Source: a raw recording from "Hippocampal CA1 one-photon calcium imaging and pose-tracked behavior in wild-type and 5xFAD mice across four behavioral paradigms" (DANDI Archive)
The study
The authors imaged dorsal CA1 in 47 wild-type and 5xFAD (amyloid model) mice in open fields and a contextual fear task, some with saline or MK-801, to study how cells represent place, movement, objects and context.

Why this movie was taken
It is one of 201 sessions, not chosen for what it shows. Wild-type female H36, 8 months, moves freely in a 44 x 44 cm arena with four fixed objects, day 2 of 4. Neurons express GCaMP6s (AAV, CAG promoter; brighter as calcium rises), viewed by head-mounted miniscope through a GRIN lens. Left: fluorescence, fixed contrast. Right: local dF/F above each pixel's 30th percentile, diffuse background subtracted, black 0 to white +47.2%; field-wide changes show only on the left. Pixel 2.53 µm. 59.43 s, 178 frames, each averaging 10 raw frames (about 0.33 s), so fast events are blurred; rigid motion correction, no bleaching correction, lossy compression. The clip starts 375 s into the session. The animal is not shown. Scored: object 1 at 44.2-45.1 s; object 3 at 10.3-11.1, 18.5-19.9 s; object 4 at 34.4-35.0, 42.8-43.4 s; rearing at 0.0-0.6, 7.2-7.8, 18.8-19.8, 24.5-26.1, 27.7-28.4, 28.9-29.5, 51.1-53.5 s. Two-second mean speed is 1-13 cm/s, highest at 44-46 s.

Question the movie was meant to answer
Which CA1 cells change in calcium, when and where in the field, and does this relate to place, movement, rearing or objects?

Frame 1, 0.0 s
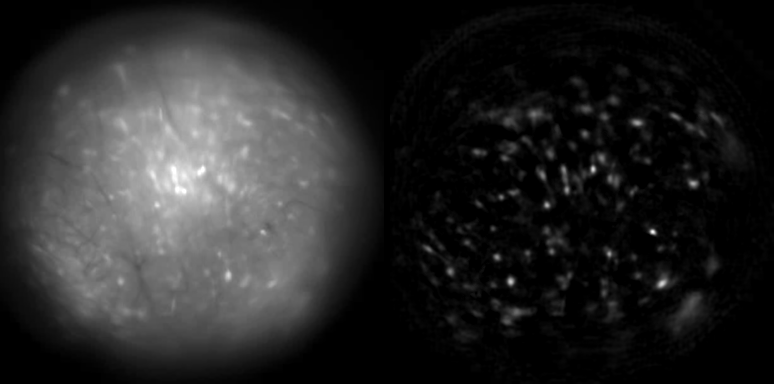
Dorsal CA1 pyramidal neurons encode where the animal is and what it is doing through sparse firing: in other work, each place cell bursts in a few locations while most of its neighbours stay quiet. Spikes, especially bursts, open voltage-gated calcium channels, and GCaMP6s turns the calcium that enters into fluorescence that decays over roughly a second or more, so a bright cell may have fired some time before. The CAG promoter is not specific to excitatory cells, so some signals could come from interneurons. The recording asks which cells become active as this wild-type mouse explores, rears and visits four objects.

At the start, activity is scattered across the population. Dozens of soma-sized spots sit modestly above their own baselines, with a few much stronger ones in the lower half of the field and toward one side, and no single active patch. Short streaks near the centre are probably obliquely viewed cell bodies or proximal dendrites. The persistently brightest central cluster in raw fluorescence is only moderate in dF/F, so expression or resting brightness probably contributes much of it. Blood vessels show as dark branches because haemoglobin absorbs light. The mouse is scored as rearing now, but one frame cannot show whether any cell responded to it.

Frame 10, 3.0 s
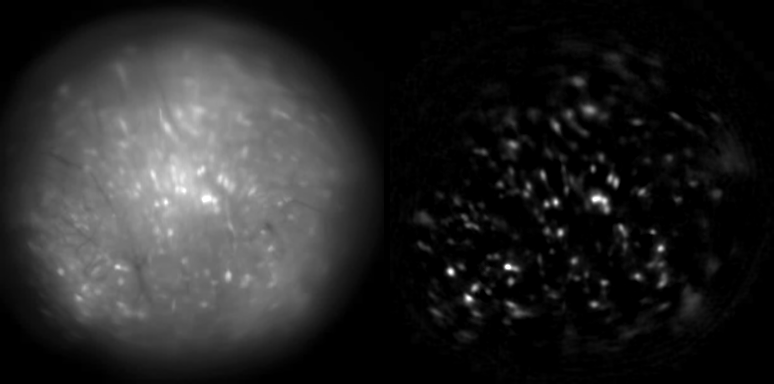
A scattered set of CA1 cells switches on almost together as the rear scored at 0.0-0.6 s ends, and others then join one after another. Within the first second about 20 of the roughly 260 sources that can be followed gain 8% or more, while most stay quiet. By 0.7 s two adjacent cells beside the bright central cluster have jumped well above baseline, along with several cells on the lower-left side; a small group just below the pair follows more slowly. The adjacent pair then dims gradually to 3.0 s, the fast rise and slow decay expected of GCaMP6s after a short burst. Another lower-left cell climbs on until about 2.0 s. Beside the lower group, a further cell joins from about 2.4 s, making that spot the brightest near the centre by 3.0 s. The raw fluorescence brightens there too, so background subtraction did not create it.

Meanwhile, two of the strongest cells at the start, on the lower-right side, have faded. The first rises begin during the rear, but no object visit is scored, and changing position or movement could equally drive them; one passage cannot separate these. Neighbours rising together may share input, but out-of-focus light could also link them.

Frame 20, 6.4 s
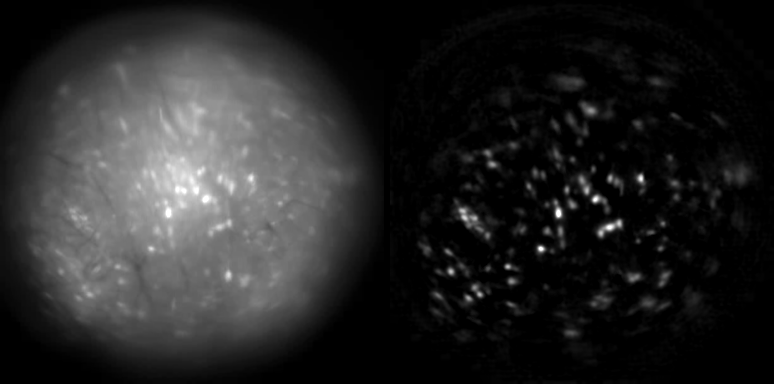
A new set of CA1 cells takes over while the earlier set declines, which is how sparse coding looks as a mouse changes place or movement. Between 4.0 and 4.7 s a short beaded bar just below the central cells switches on along its whole length, in raw fluorescence too, then stays bright. It is probably either several touching cells with shared input or one cell with a proximal dendrite. A compact cell to its lower left appears at about the same time and strengthens by 5.4 s. On the left side, an elongated, granular patch builds gradually from about 3.7 s to 6.4 s, suggesting sustained or repeated firing in a group of cells or processes.

Later, one cell right of centre brightens by 5.4 s, and another, left of centre, by 6.4 s. The earlier bright central and lower-left cells fade over seconds. No rear or object visit is scored here, so neither is needed for this turnover.

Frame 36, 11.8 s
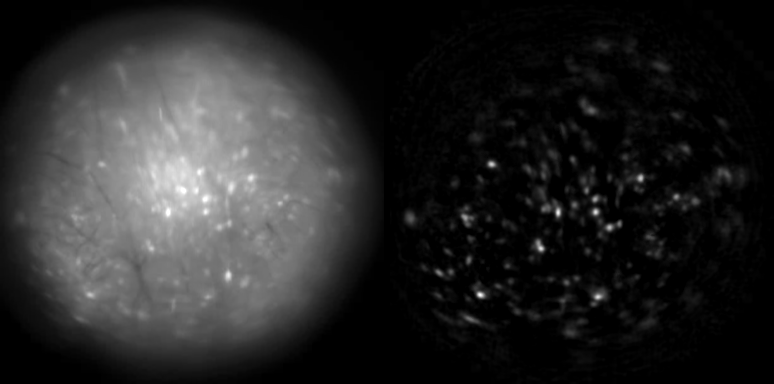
A new group of widely separated CA1 cells switches on from about 6.4 s, so the rear scored at 7.2-7.8 s did not start it. An upper-left cell, a lower-left cell and a small right-side cluster are all climbing by 6.4-6.7 s and are near their peaks by about 7.4 s, in raw fluorescence too; only a lower-right cell makes much of its slower rise during the rear. The mouse is in a corner, moving at about 3 cm/s, so location is a plausible drive. Transients in this recording typically take about 2-5 s to halve, so slow decay partly explains why these cells are still visible at 11.8 s, but the upper-left cell dips and rises again around 8.7 s, so it probably fires more than once.

The beaded bar and the granular left patch also jump a second time at 8.4-9.1 s, suggesting renewed firing, before both decline. The lower-left vessels do not sharpen as the patch fades, so its loss is probably real. Overall, fewer cells are strongly active by 10-12 s, although the mouse then averages about 11 cm/s and visits object 3 (10.3-11.1 s), so neither running nor contact brings broad strong recruitment. Two cells stacked just right of centre do appear, the lower from 10.7 s and the upper from 11.8 s.

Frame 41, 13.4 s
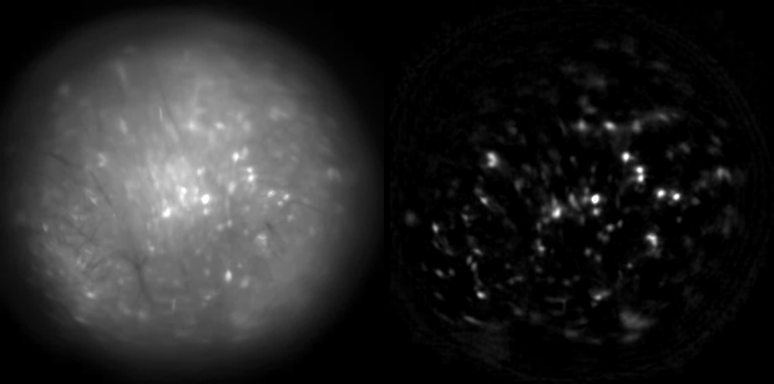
A new group of CA1 cells switches on one after another, mostly in the right half of the field, as the mouse stops in the centre zone of the arena. It averaged about 11 cm/s at 10-12 s and only about 1 cm/s at 12-14 s, so travel through successive positions is an unlikely drive. Firing tied to this stopping place, or activity that accompanies stillness, fits better, though neither is shown. The upper of the two stacked cells right of centre, the same one that was brightest near the centre at 3 s, turns on again between 11.4 and 12.1 s and stays bright, while its partner stays moderate, so these neighbours are not simply sharing one signal. Farther right, one cell climbs steadily from about 11.8 s, and a second cell joins an already active one just below it by 13.1 s. Two cells nearer the right side then rise steeply from 12.8 to 13.4 s. The strongest of these rise in raw fluorescence too.

A stagger of more than a second fits successive recruitment better than one population-wide burst. No rear or object contact is scored; the object 3 visit ended under a second before the first of these onsets, so a delayed response is possible but unproven.

The upper-left cell's spot widens into a crescent, probably because a touching neighbour joined, while the lower-left and lower-right cells fade.

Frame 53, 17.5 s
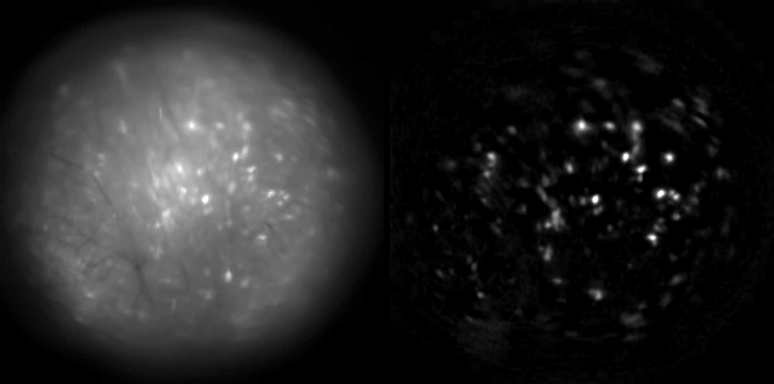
The right-sided group of CA1 cells stays bright while the mouse remains almost still, at about 2 cm/s, in the centre zone, but only some of its cells seem to keep firing. The strong cell just right of centre goes on rising to about 15.8 s, and the upper member of the cell pair farther right holds near 50% above baseline from 14.1 to 17.5 s; both fit sustained firing. The other strong cells exceed the display limit, which hides their decline: the brightest one toward the right edge peaks near 75% at 14.4 s and is down to about 54% by 17.5 s, and the pair's lower member falls from about 70% to 47%. A burst followed by slow GCaMP6s decay is enough to explain those.

A touching third cell joins the right-edge group by 14.1 s. The cell left of centre peaks at about the same time, then fades into a dimmer, irregular patch, while many lower-left cells also decline.

From about 16.5 s a new cell lights up above the right-edge group, in raw fluorescence too, and from about 17.1 s a central cell begins to rise. A streak also extends below the right member of an upper row of three cells, probably a process or several overlapping cells. No rear or object contact is scored. These late cells precede the object 3 visit at 18.5 s, so approach or position could drive them, but neither is established.

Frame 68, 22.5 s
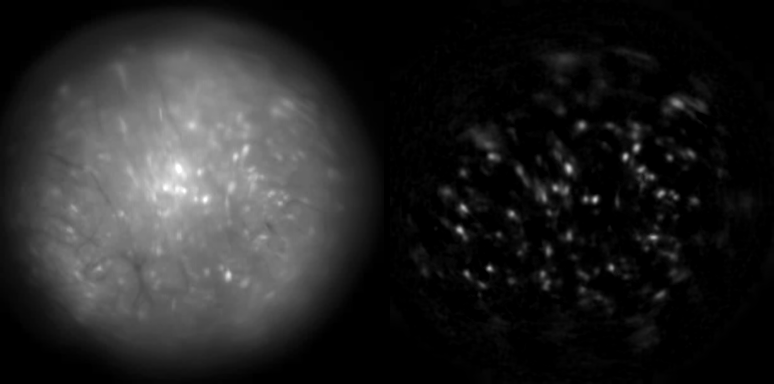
Different CA1 cells switch on before, during and after the combined rear and object 3 visit. The central cell has been rising since about 17.1 s and has levelled off by about 18.5 s, so neither event started it. Around the events, the strong cell right of centre gains an active left-hand neighbour between 18.5 and 19.1 s, a cell emerges at the foot of the upper streak between 18.5 and 19.8 s, and a lower central cell that was already moderate steps up by 19.1 s. These rises coincide with contact (from 18.5 s) and rearing (from 18.8 s), but the two overlap and the mouse has just reached the wall, so object, posture and place cannot be separated. Field-wide glow steps up by 4% at 19.1 s and drops by 3% at 19.8 s, too small and brief to explain the cells' lasting rises.

The lower cell soon weakens, while the central cell and adjacent pair stay bright for seconds and the pair dims clearly by 22.5 s. The right-edge group also declines. By 22.5 s, as the mouse runs along the wall at about 10 cm/s, many left-side and lower cells become moderately active, several in raw fluorescence too; running or new positions are likelier drives than rearing or objects, which are not scored then. The central oblique streaks change shape and place, so different processes or a slight focus shift may contribute.

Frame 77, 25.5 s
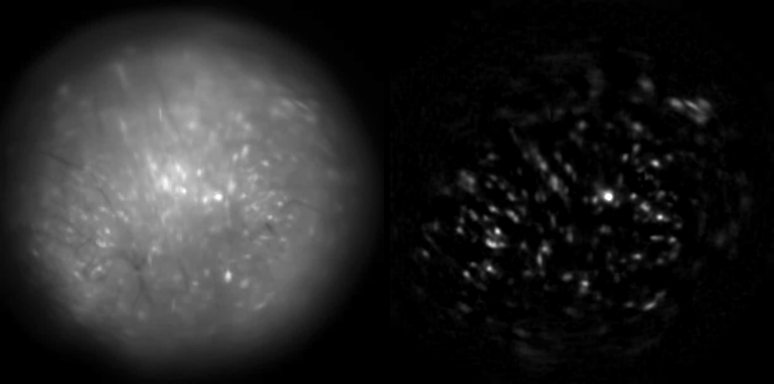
One CA1 cell now fires strongly, probably in sustained bursts, while its neighbours quiet. It lies just right of the adjacent pair, starts rising at about 22.8 s, is clear by 23.5 s, becomes the brightest cell by 24.2 s and is still climbing slowly at 25.5 s, in raw fluorescence too. The pair dims as it rises, so they are not sharing one signal. The onset comes while the mouse is still running along the wall, well over a second before the rear scored from 24.5 s, so the rear itself did not start this response; the approach to the corner, which it enters at 24.3 s, or movement leading up to the rear could have. The faint glow around the cell is probably scattered light.

The earlier central cell keeps fading, while two right-side cells strengthen by 24.2-24.5 s. A compact left-side group brightens only between 24.8 and 25.5 s, during the rear, and is a better candidate for a rear-related response, though one event in one corner cannot show that. Many small left-side spots also emerge, and the central oblique streak lengthens then narrows, so a slight focus shift may contribute there.

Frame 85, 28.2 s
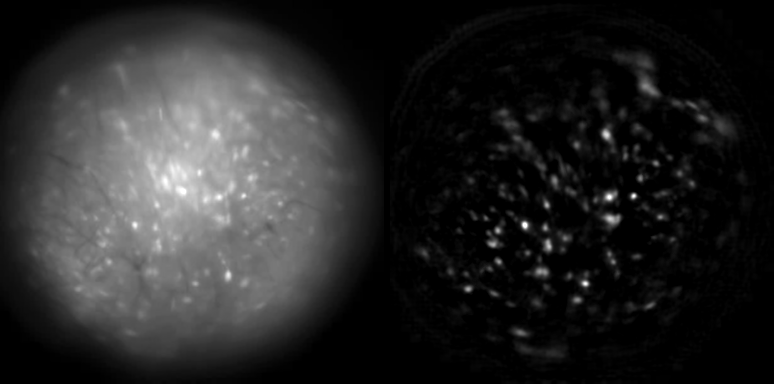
Two successive sets of CA1 cells switch on, one around the end of the first rear (26.1 s) and one around the start of the next (27.7 s), and they involve different cells. Between 25.9 and 26.5 s, a cell left of centre and another to its lower right turn on. A compact cell just right of the dominant one, faint at 25.9 s, also strengthens. The lower cell fades within about two seconds while the other two stay bright, so those two probably fire longer. The dominant cell slowly dims.

By 27.9 s, a cell above the dominant one, a crescent just below it and a lower cell have appeared. The first two strengthen by 28.2 s, in raw fluorescence too. The crescent is probably touching cells.

The left-side group proposed as rear-related dims during this second rear, weakening that idea; position or movement may matter more. The diffuse upper-right patch and altered streaks coincide with a bright rim, so slight tissue motion or a focus shift may produce them.

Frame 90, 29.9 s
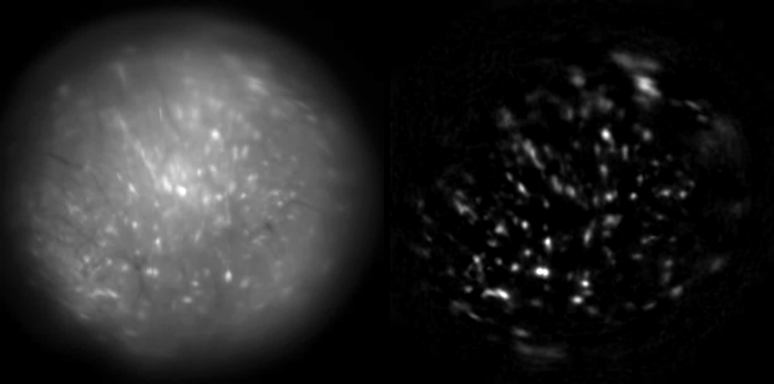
A touching pair of CA1 cells in the lower field, left of centre, becomes the clearest new response, and its rise tracks the two rears closely. It climbs from baseline to a moderate level during the rear of 27.7-28.4 s, holds level to 28.9 s, then jumps again by 29.2-29.5 s, during the rear scored at 28.9-29.5 s, with both cells distinct in raw fluorescence. The cell above the former dominant one rises in the same two steps and stays bright. Yet the pair was silent during the longer rear at 24.5-26.1 s, when the mouse was in a corner rather than along the wall. Rearing at this location would fit better than rearing alone, but location alone remains possible.

The earlier dominant cell, its right-hand neighbour and the cell left of centre fade, consistent with reduced firing.

On the lower-left side, a curved row of probable cells or processes appears abruptly by 28.9 s. Vessel-like outlines nearby and sharper oblique streaks near the centre appear at about the same time, while diffuse raw glow then falls, so a focus shift or tissue motion between rears probably contributes; these are weaker evidence of firing than the pair.

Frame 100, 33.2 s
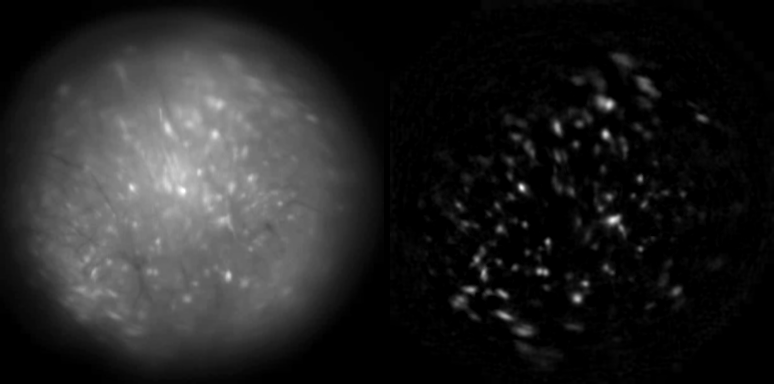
The rear-associated CA1 cells decline while a smaller set, spread across the field, takes over with no rear or object visit scored. The touching lower pair dims steadily from 29.9 to 33.2 s, as expected when firing slows and GCaMP6s calcium signals decay. An upper cell or touching pair brightens between 30.9 and 32.2 s and stays bright, while a lower right-side cell rises only briefly, around 30.6-31.6 s.

The clearest late response is just right of centre: a dim patch strengthens from 32.2 s and by 33.2 s is a bright spot with thin extensions, in raw fluorescence too. It is probably a soma with proximal dendrites, although overlapping cells or processes could look the same. It begins about two seconds before object 4 contact, so approach or position could drive it, but contact itself did not start it.

The cell left of centre stays bright throughout. The central streaks break up and lower-left vessels look sharper, so a focus shift probably contributes to the changes there.

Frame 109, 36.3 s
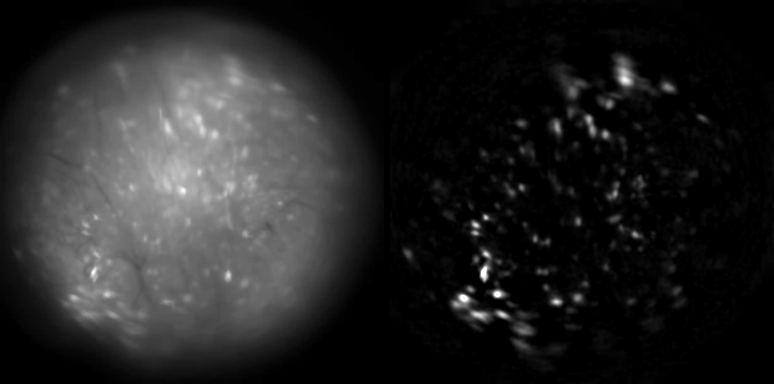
Activity in CA1 shifts to a cluster of lower-left cells and a few upper ones around the object 4 visit (34.4-35.0 s), but most of the switch begins before contact. Between 33.6 and 34.2 s an elongated lower-left cell, or touching pair, brightens steeply, as do several cells below it, in raw fluorescence too. An upper-right cell or overlapping group and a short chain of two upper cells rise at about the same time. Approach or position therefore explains these onsets better than touch. The elongated cell stays very bright to 35.6 s, probably through repeated firing, then weakens by 36.3 s.

A lower-left cell farther up also appears by 34.2 s, and a partner just below it is clear by 35.3 s, so only this later recruit could follow contact.

The soma-like spot with extensions fades from 33.6 s, before and through the visit, and the cell left of centre dims too, arguing against contact-driven firing in either. The hazy upper patch at 36.3 s may be out-of-focus cells or a focus shift.

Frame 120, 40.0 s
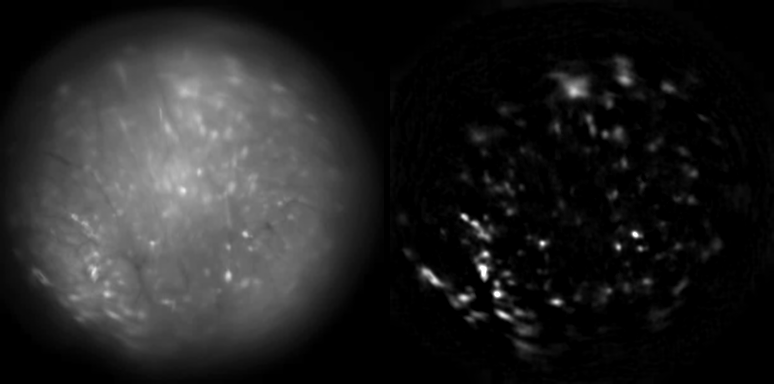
CA1 activity keeps turning over between scored behaviours, with no rear or object contact from 36.3 to 40.0 s, so changing position or movement is a more likely drive. By 36.9 s, two neighbouring cells right of centre and a compact cell left of centre brighten, in raw fluorescence too. A third cell joins the right-hand pair by 38.3 s, and all are still active at 40.0 s, probably through repeated firing. The strongest cell near the lower-left edge fades, while the elongated cell above it, thought to be weakening, remains bright.

The hazy upper patch strengthens gradually to about 38.6 s and persists, favouring sustained activity in out-of-focus cells over a momentary focus shift. A second diffuse patch, to its left, swells and dims within about two seconds.

An elongated left-edge signal grows from 38.3 s. Nearby, the stacked lower-left pair becomes an oblique bar, then abruptly a beaded row by 40.0 s; this may be more cells or processes firing, but a focus shift or tissue motion could also reshape it.

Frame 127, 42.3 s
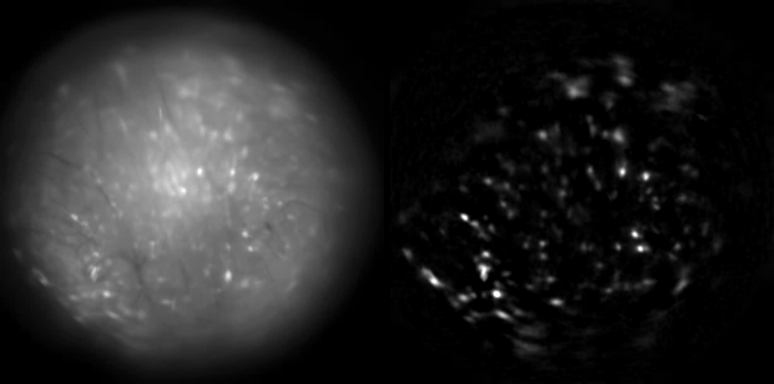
CA1 activity moves from the lower-left cluster toward cells right of centre, just before the second object 4 visit (42.8-43.4 s). One right-side cell emerges by 41.0 s and strengthens through 42.3 s. A neighbour to its left rises only from 42.0 to 42.3 s, and both are distinct in raw fluorescence. Below them, the brightest cell of the earlier trio stays active, while its lower-right partner strengthens from about 41.6 s and the third cell dims. These neighbours therefore carry separate signals.

The lower-left cells remain active but mostly decline, and the compact cell left of centre fades. The first object 4 approach coincided with lower-left recruitment, whereas this one recruits different cells, so the object alone does not explain either set; route, heading or movement could differ. Contact has not begun.

The beaded row lasted over a second, then faded unevenly, leaving its upper cell brightest, which favours several separately active cells. Raw glow near the centre also rises, possibly from out-of-focus activity or a focus shift.

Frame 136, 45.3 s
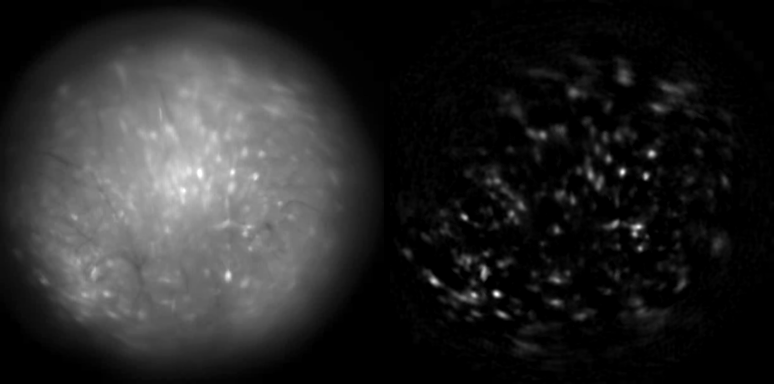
CA1 activity first follows a few cells through the object 4 visit, then spreads to many weaker cells as the mouse runs fastest and visits object 1 (44.2-45.1 s). The left member of the right-side pair, already rising before contact, peaks around 43.0-43.3 s and dims by 45.3 s while its neighbour changes less. Contact therefore did not start its response, though it could have prolonged it. A compact cell below centre also strengthens around 43.6 s, then weakens.

Between 44.3 and 45.0 s, a cell above the pair appears and strengthens, the clearest new response, during contact and fast movement that cannot be separated. A transverse streak beside the former trio, faint from 43.6 s, brightens in raw fluorescence too, probably a process or touching cells. Oblique chains also emerge left of centre and near it while central raw glow rises. Running-related input could recruit many cells, as it may have done around 22 s during an earlier run, but the lower-left vessels lose contrast as the glow rises, so scattered light or a focus shift may also contribute. The older lower-left cells mostly decline.

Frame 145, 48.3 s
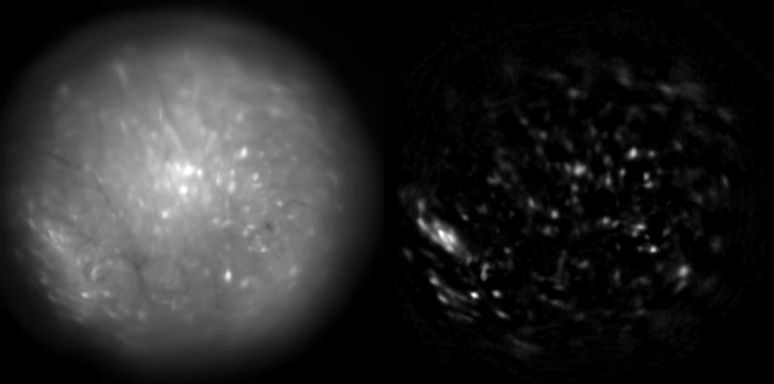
After the fast run and object 1 visit, the broad, weak activity across CA1 subsides and a dense left-side group takes over. This elongated, granular patch, over 100 µm long, is faint at 46.3 s, strong by 47.0 s, levels off near 47.7 s and persists at 48.3 s, in raw fluorescence too. It is not the patch seen at 3.7-9 s: it lies about 70 µm away without overlapping it, and neither lit up during the other's episode. It starts about a second after contact ended, as the mouse slows from its fastest run but is still moving at about 7 cm/s, with no rear scored; position or the change in speed could drive it. A local group of cells or processes probably fires together here. Because CAG is not neuron-specific, glial calcium is also possible.

Meanwhile the oblique chains, transverse streak and left member of the right-side pair fade. A central cell strengthens from 47.7 s, a lower-right one brightens from about 47.0 s, and a cell above the pair, left of the earlier recruit, is newly bright at 48.3 s. A faint vertical streak in the lower field is more doubtful, as a focus shift could reveal it.

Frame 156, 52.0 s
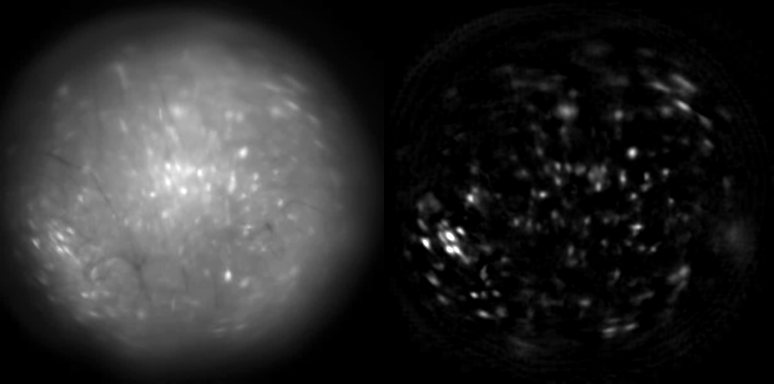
Separate soma-sized cells now switch on one after another within and beside the dense left-side patch. Its core keeps brightening to about 50.4 s, and at least two cells that were silent in the early glow turn on only from about 49 s: one beside the core is near its peak by 50.4 s, and one at the outer edge is still rising at 52.0 s. Several spots are distinct by 50.4 s, in raw fluorescence too, while the smooth glow between them fades only from about 51 s. These staggered onsets favour individual neighbouring neurons over one blurred source. The glow itself could still be out-of-focus neurons, neuropil or glial calcium. The cluster is active before the rear begins at 51.1 s, so rearing did not start it. The newly bright cell above the right-side pair likewise peaks around 49.7-50.7 s, then dims during the rear.

A cell left of centre, faint at 51.4 s and bright by 52.0 s, is a better rear-related candidate, along with a hazy upper spot, but position remains possible. Upper-right streaks strengthen from 49.7 s and central streaks give way to spots by 52.0 s; a rim visible from about 50.7 s suggests tissue motion contributes.

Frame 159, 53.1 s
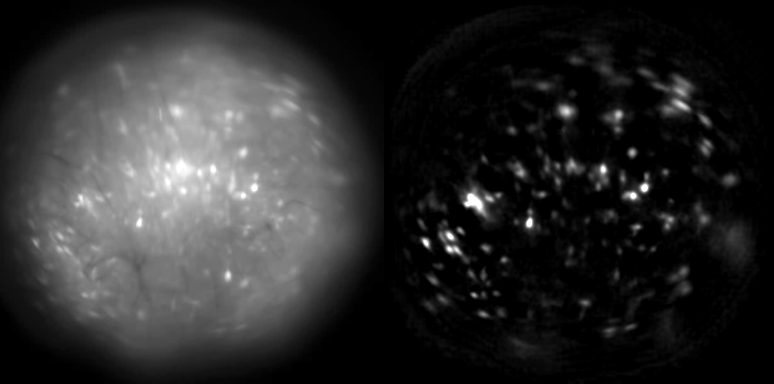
Many separated CA1 cells and one local group switch on almost together during the long rear, the largest joint recruitment so far, while the earlier left-side cluster declines. About 25 of some 260 sources gain 8% or more between 51.4 and 52.7 s. The rear-related candidate left of centre brightens steadily to 53.1 s and grows into an irregular patch. Raw fluorescence shows several small spots there, so touching neighbours or processes probably joined it, with scattered light filling the gaps. Two neighbours right of centre and a central cell start at about 52.0 s too, and a compact cell to the patch's lower right follows at 52.0-52.4 s. All are distinct in raw fluorescence and hold their positions, which favours calcium entry over a focus shift. The left of the two neighbours was also bright around the end of the corner rear at 26 s.

The clearest rises begin 0.6-1.3 s after rearing started at 51.1 s, so they fit sustained rearing, head movement or a held location beside the wall better than rear onset. Field-wide glow climbs by several percent as well. The two hazy upper spots also strengthen, probably from out-of-focus cells.

